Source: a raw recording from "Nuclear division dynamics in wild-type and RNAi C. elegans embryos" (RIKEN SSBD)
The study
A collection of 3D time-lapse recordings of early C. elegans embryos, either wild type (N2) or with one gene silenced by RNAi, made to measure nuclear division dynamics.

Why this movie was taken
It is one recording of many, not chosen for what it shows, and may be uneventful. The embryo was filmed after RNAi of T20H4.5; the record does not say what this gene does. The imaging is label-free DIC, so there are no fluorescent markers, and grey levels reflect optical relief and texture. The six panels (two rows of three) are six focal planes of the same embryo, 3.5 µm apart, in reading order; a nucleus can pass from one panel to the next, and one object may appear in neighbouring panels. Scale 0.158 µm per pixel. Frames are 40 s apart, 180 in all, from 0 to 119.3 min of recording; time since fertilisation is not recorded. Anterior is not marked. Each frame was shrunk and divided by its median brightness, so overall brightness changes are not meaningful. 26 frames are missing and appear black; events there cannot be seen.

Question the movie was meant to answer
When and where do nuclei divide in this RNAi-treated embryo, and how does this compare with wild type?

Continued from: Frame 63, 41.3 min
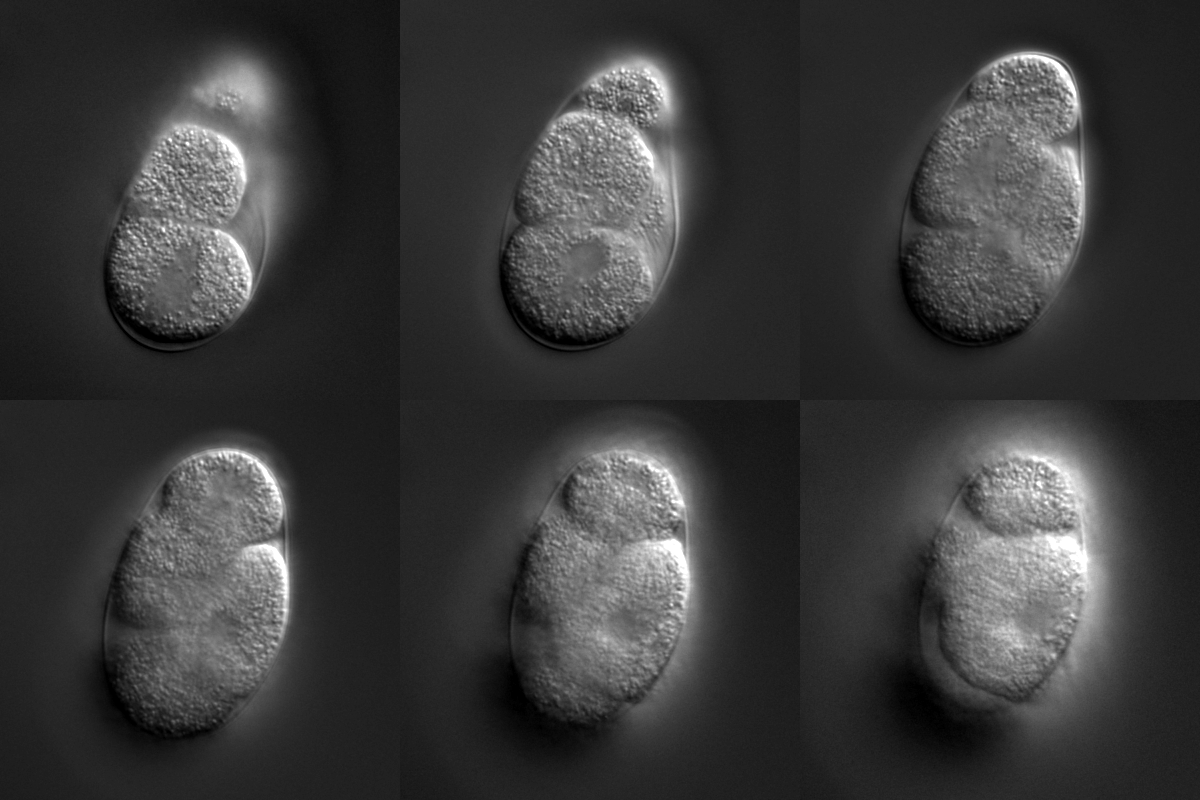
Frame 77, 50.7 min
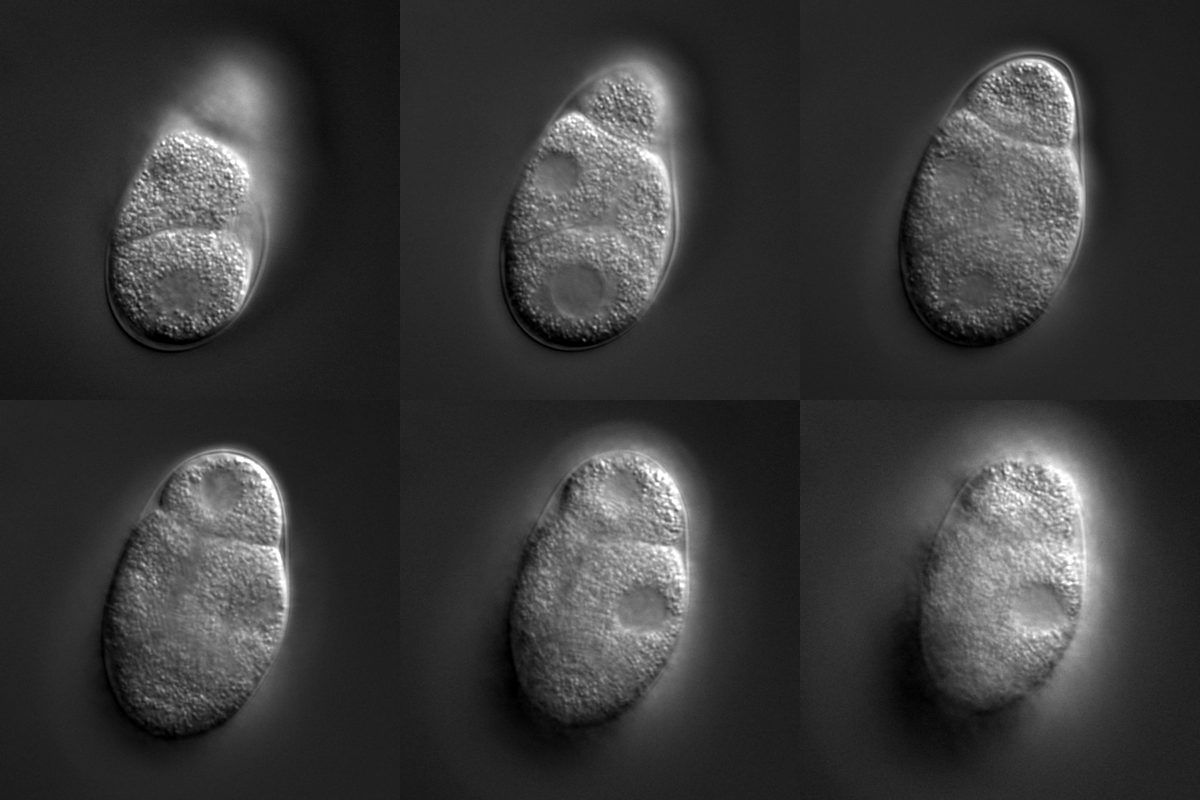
The embryo is now four cells in interphase, each rebuilding a nucleus while flattening against its neighbours. P1's cytokinesis finishes early in the interval: the boundary between P2 and EMS reaches the middle planes from 42.7 min and is complete in them by 44.7 min.

ABa's nucleus, re-forming since 40 min, enlarges fastest until about 46 min and becomes a round disc with a crisp rim, the largest of the four. ABp's nucleus sharpens more gradually in the deepest planes. Both P1 daughters follow together: P2's nucleus and a small EMS nucleus are recognisable by 44.7 min and clear by 46.0 min, so the AB daughters keep their lead. The growth probably reflects nuclear import and chromatin decondensation.

The deep clefts between cells close into broad, flatter contacts, mostly by 44.7–46 min, as expected when post-cytokinetic cortical tension falls and adhesion spreads.

No nucleus has visibly broken down about 14 min after AB's furrow began. In a wild-type embryo of the same collection the AB daughters are already cleaving by then, so this interphase is prolonged.

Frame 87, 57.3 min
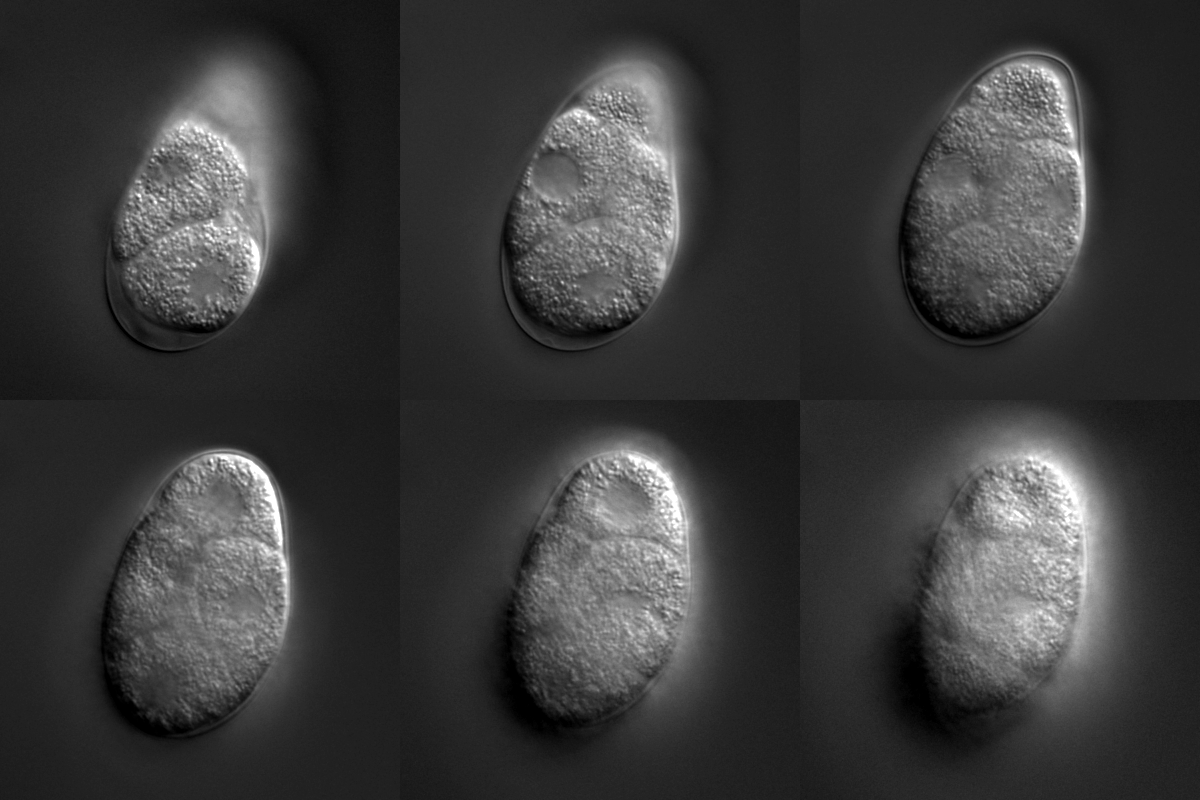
ABa and ABp have entered mitosis nearly together and ahead of EMS and P2, the order expected in wild type, where AB descendants cycle faster. ABa's crisp nuclear rim weakens around 54.0 min and gives way to an irregular clear area displaced to one side by 55.3–57.3 min. ABp's nucleus is still recognisable at 55.3 min, then fades into diffuse patches, so its envelope probably breaks down slightly later. These areas are likely forming spindles, but their axes are not resolved and neither cell has a furrow.

ABa also draws back from the anterior eggshell, mostly after 52.7 min, and bulges against EMS. This fits mitotic rounding, as rising cortical actomyosin tension pulls the cell toward a sphere.

EMS and P2 keep distinct nuclei, which have enlarged and remain in interphase or early prophase. About 21 min separates AB's probable breakdown from ABa's, while a wild-type embryo of this collection takes about 14 min from AB's furrow to its daughters' furrows. The delay therefore lies largely in interphase, and the lineage asynchrony survives.

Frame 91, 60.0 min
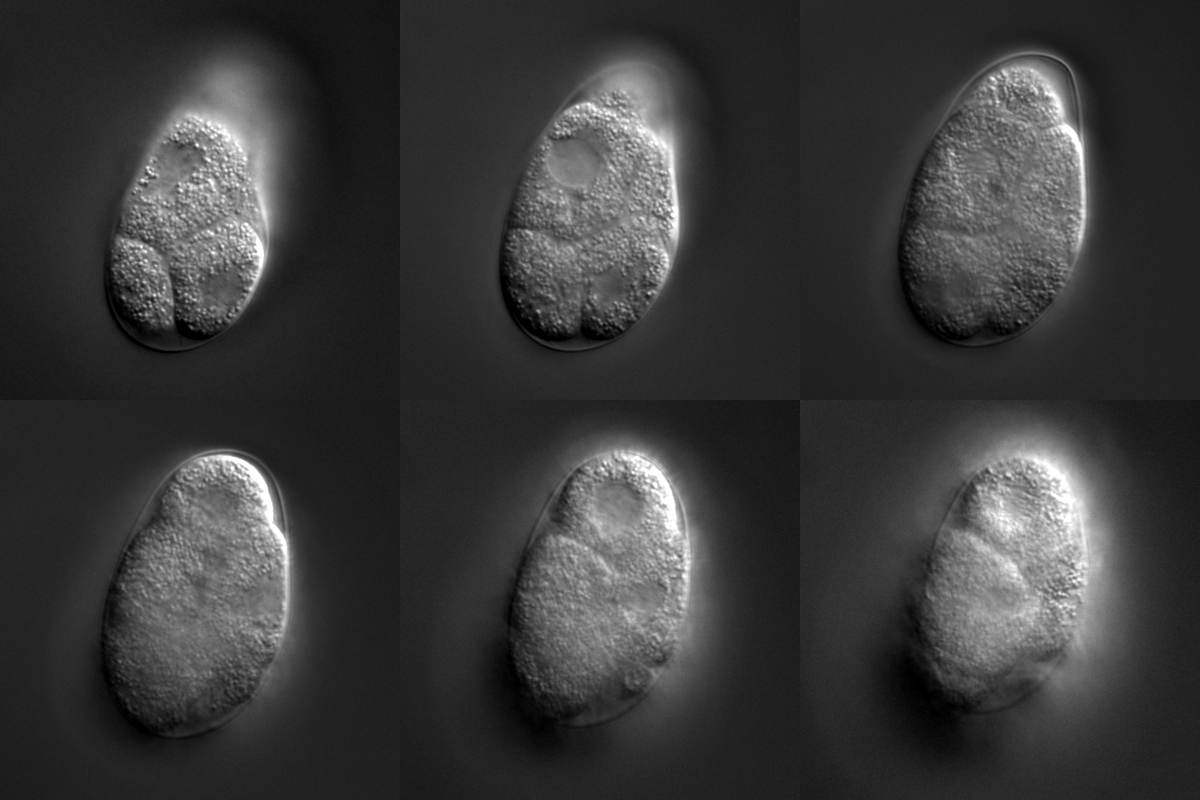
ABa is cleaving across its width, and ABp is probably dividing with it, so both AB daughters still precede EMS and P2, as in wild type. ABa's clear area elongates toward the anterior side around 58.0–58.7 min, then the cortex indents at the anterior end by 58.7 min. By 60.0 min the furrow fully separates two rounded profiles in the shallowest plane and cuts into the second, but only notches the third, so the contractile ring is closing but still open in the cell's interior. Whether it closes faster on the shallow side cannot be told, because a plane grazing the cell's cap shows any furrow as complete first. The new daughter fills the anterior perivitelline gap.

ABp's deep profile becomes a rounded lobe with a sharpening oblique edge, while another lobe bulges beside P2 in the middle planes. These are probably its separating daughters, though displaced neighbours could contribute.

EMS keeps a large, smooth nucleus that shifts posteriorly. P2 keeps its nucleus in the deeper planes but retreats from the second plane, probably pushed by its neighbours. About 22 min separates AB's first dip from ABa's, close to the previous 21 min and well above the 14 min of a wild-type embryo of this collection, so the cycle looks uniformly stretched.

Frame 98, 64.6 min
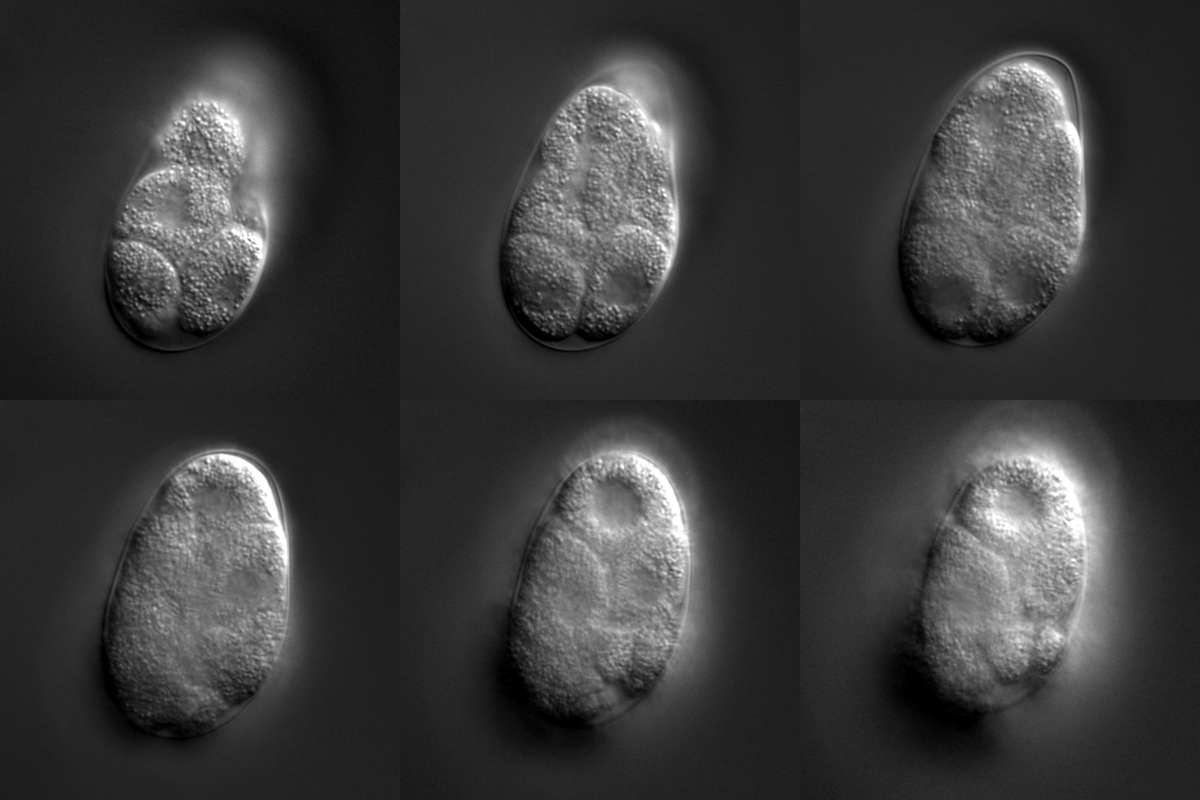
EMS has entered mitosis and begun cleaving along the embryo's long axis, while P2 is still waiting. EMS's nucleus keeps its smooth outline at 60.6 min, then loses its rim and stretches by 61.3 min, so envelope breakdown probably falls about then. By 62.6 min the clear zone has lengthened along the anterior–posterior axis, probably an assembled spindle. At 64.6 min a deep cleft sets off a rounded posterior lobe, presumptive E, from presumptive MS in the shallowest plane. The second plane shows no clear boundary, so cytokinesis is incomplete. In wild type, signals from P2 orient EMS's spindle this way, so this axis suggests P2–EMS signalling works despite the RNAi.

The ABa daughters re-form nuclei, seen as growing clear areas, and a boundary between the deep lobes sharpens, supporting ABp's division.

P2's nucleus stays distinct. EMS's furrow trails ABa's by about 4–6 min, so lineage order persists.

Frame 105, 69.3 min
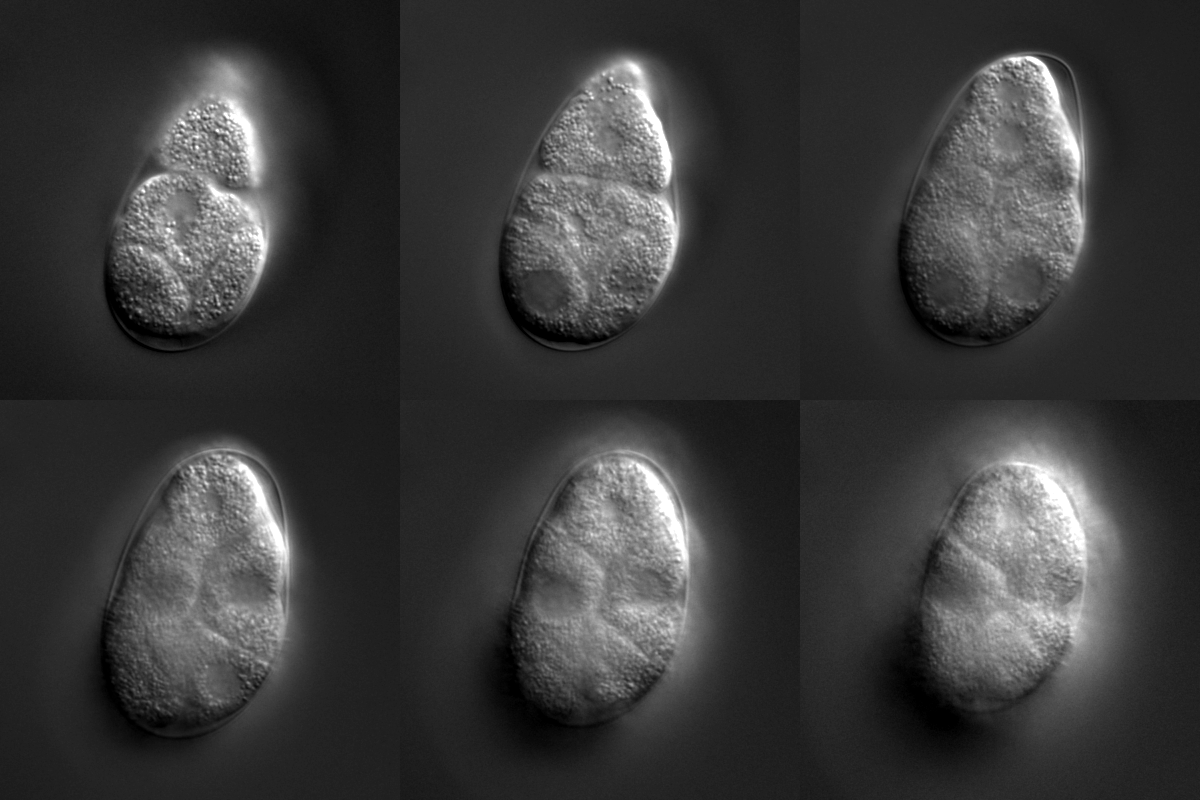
EMS finishes its lengthwise division, leaving MS beside a more posterior E, while P2 enters mitosis last. The EMS furrow cuts into the second plane by 66.0 min, crosses it by 68.0 min and reaches the third, so the contractile ring has closed through most of the cell. The E–MS contact then flattens, as expected when cortical tension falls and adhesion spreads. Clear areas in both daughters, including a rounder disc in presumptive E by 69.3 min, are probably re-forming nuclei.

P2's nucleus keeps its rim to 67.3 min, looks smaller at 68.0 min, is irregular by 68.7 min and has faded to an ill-defined clear area by 69.3 min. Its envelope therefore probably broke down around 68 min, about 7 min after EMS's, and a spindle is likely present now, though movement in depth could contribute. No P2 furrow is visible.

Paired clear nuclei flanking a boundary in the deeper planes firm up ABp's division, and the ABa daughters' nuclei have become round discs. The lineage order AB daughters, EMS, P2 thus remains wild-type-like, with lags that are probably stretched along with the cycles.

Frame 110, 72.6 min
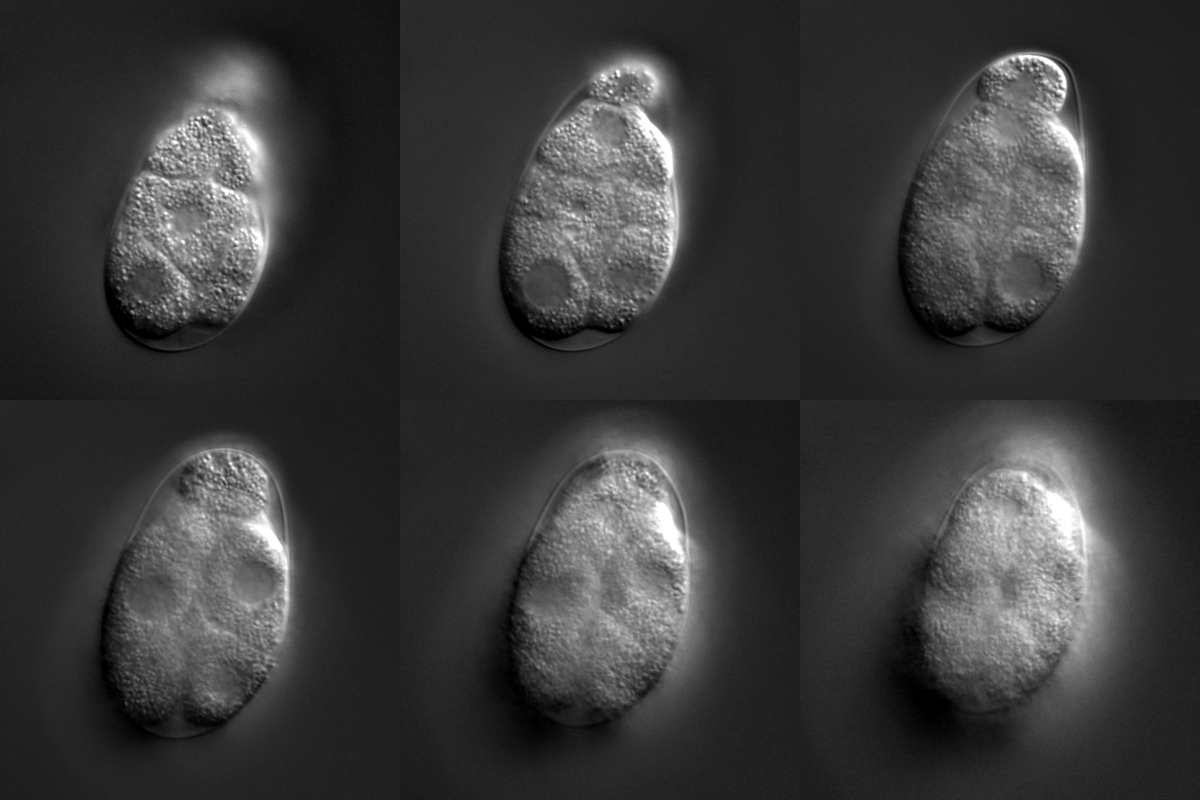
P2 is dividing unequally at the posterior tip, giving off a small presumptive P3 and leaving the larger presumptive C in the deeper planes. The cortex indents by 70.0 min, only about 2 min after P2's envelope was lost, and a rounded lobe is set apart in the third and fourth planes by 70.6 min. By 72.6 min it is sharply bounded from the second to the fourth plane, though abscission cannot be judged. P3 buds next to E; in wild type, P2's reversed polarity puts germline determinants on that side, so polarity still looks intact. The embryo is now reaching eight cells.

E's nucleus becomes a compact disc close to P3, consistent with continued reassembly.

ABa's daughters draw apart at the anterior end, opening a cleft by 71.3–72.6 min. Their nuclei keep crisp rims, so they are still in interphase and mitotic rounding is unlikely. The cleft more probably reflects cells shifting their contacts as P2 changes shape and fluid is redistributed inside the shell.

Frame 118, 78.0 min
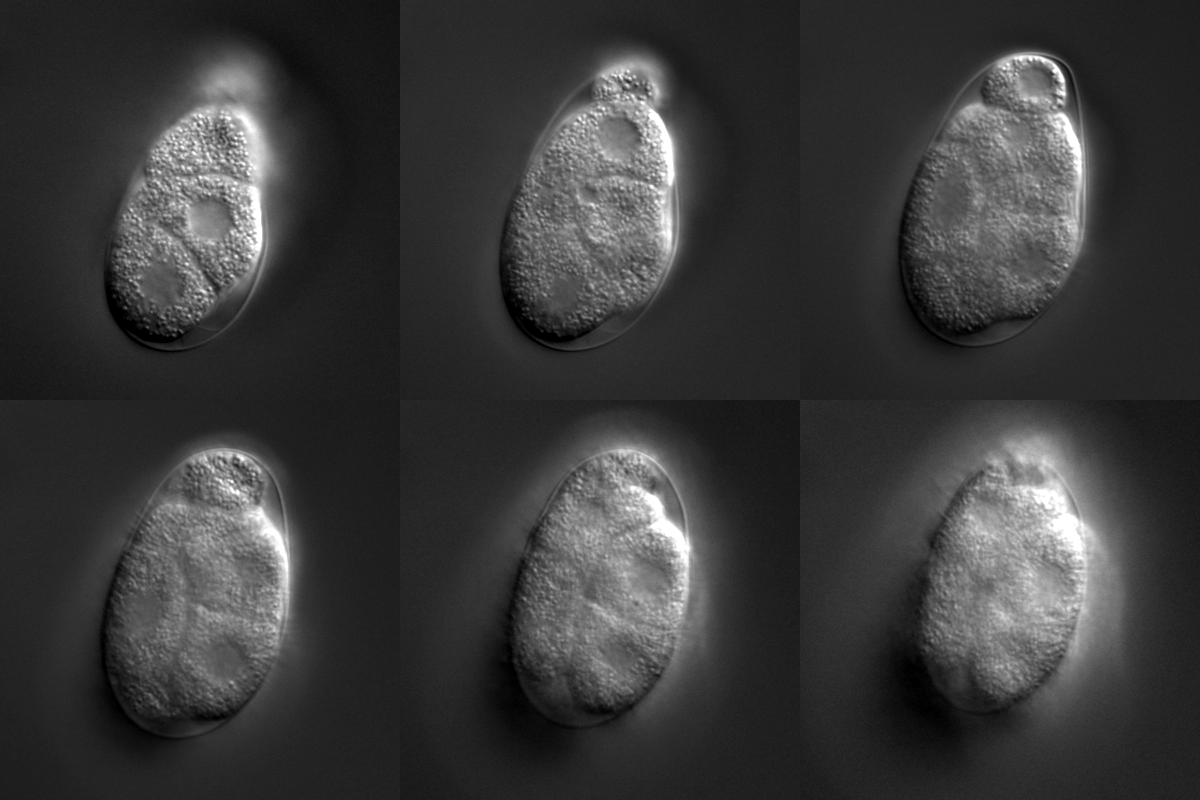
The eight cells are rearranging inside a stationary eggshell while the youngest rebuild their nuclei and the oldest, the AB granddaughters, probably approach or enter mitosis. One ABa daughter sinks out of the shallow planes, its nucleus shifting from the third toward the fourth plane, while its sister's nucleus becomes clearest in the first. One ABp daughter rises as the other deepens, and MS slides over toward the sinking side. These coordinated shifts suggest partial rolling about the long axis, perhaps driven by cortical flow and changing contacts, and they fit the cleft that opened anteriorly between the ABa daughters.

MS's nucleus grows into a crisp disc, fastest after about 74.6 min, and P3's appears around then, consistent with nuclear import.

By 77.3–78.0 min, the shallow ABa daughter's nuclear rim is uneven and one ABp daughter's nucleus is elongated and diffuse. Envelope breakdown is probably near, though depth shifts could blur them; no AB furrow is visible yet.

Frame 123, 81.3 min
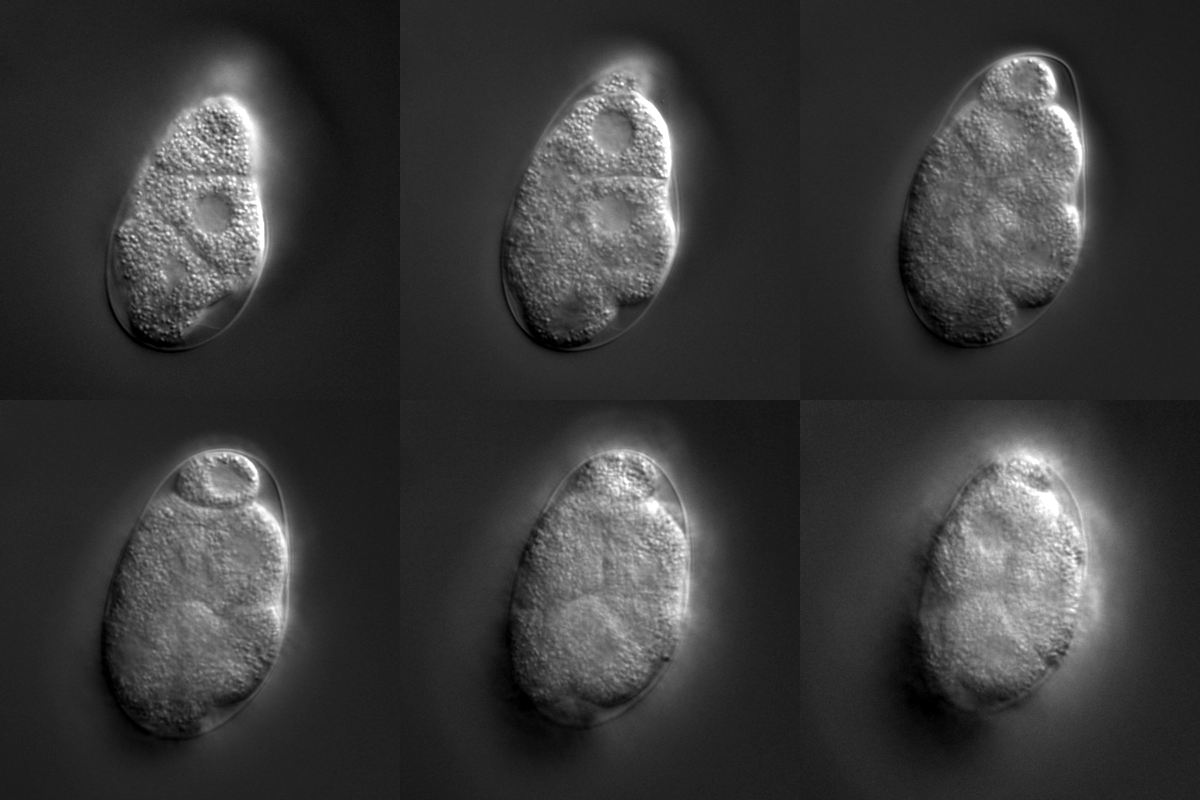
The AB granddaughters are now in mitosis as a near-synchronous group, while MS, E and P3 stay in interphase or early prophase, as wild-type order predicts. The shallow ABa daughter's nucleus shrinks and blurs from 79.3 min and is gone by about 80.6 min, leaving only an irregular clear area. The deeper ABa daughter and the elongated ABp daughter lose recognisable nuclei by about 80 min, so envelope breakdown probably spans 78–80 min; the other ABp daughter is not resolved.

At 80.6–81.3 min the shallow ABa daughter draws in from its neighbours, and a sharp cleft opens anteriorly in the second and third planes. A rounded profile also emerges in the deeper planes. These fit mitotic rounding and perhaps the first furrow, but the cleft could simply be a neighbour contact reopening.

MS and E keep crisp nuclei, now clear in the second plane, and P3's moves to the fourth. This could be cells pushed deeper by dividing neighbours, or a focus shift. The AB cycle, about 24 min since ABa's breakdown, is a little longer than the previous round.

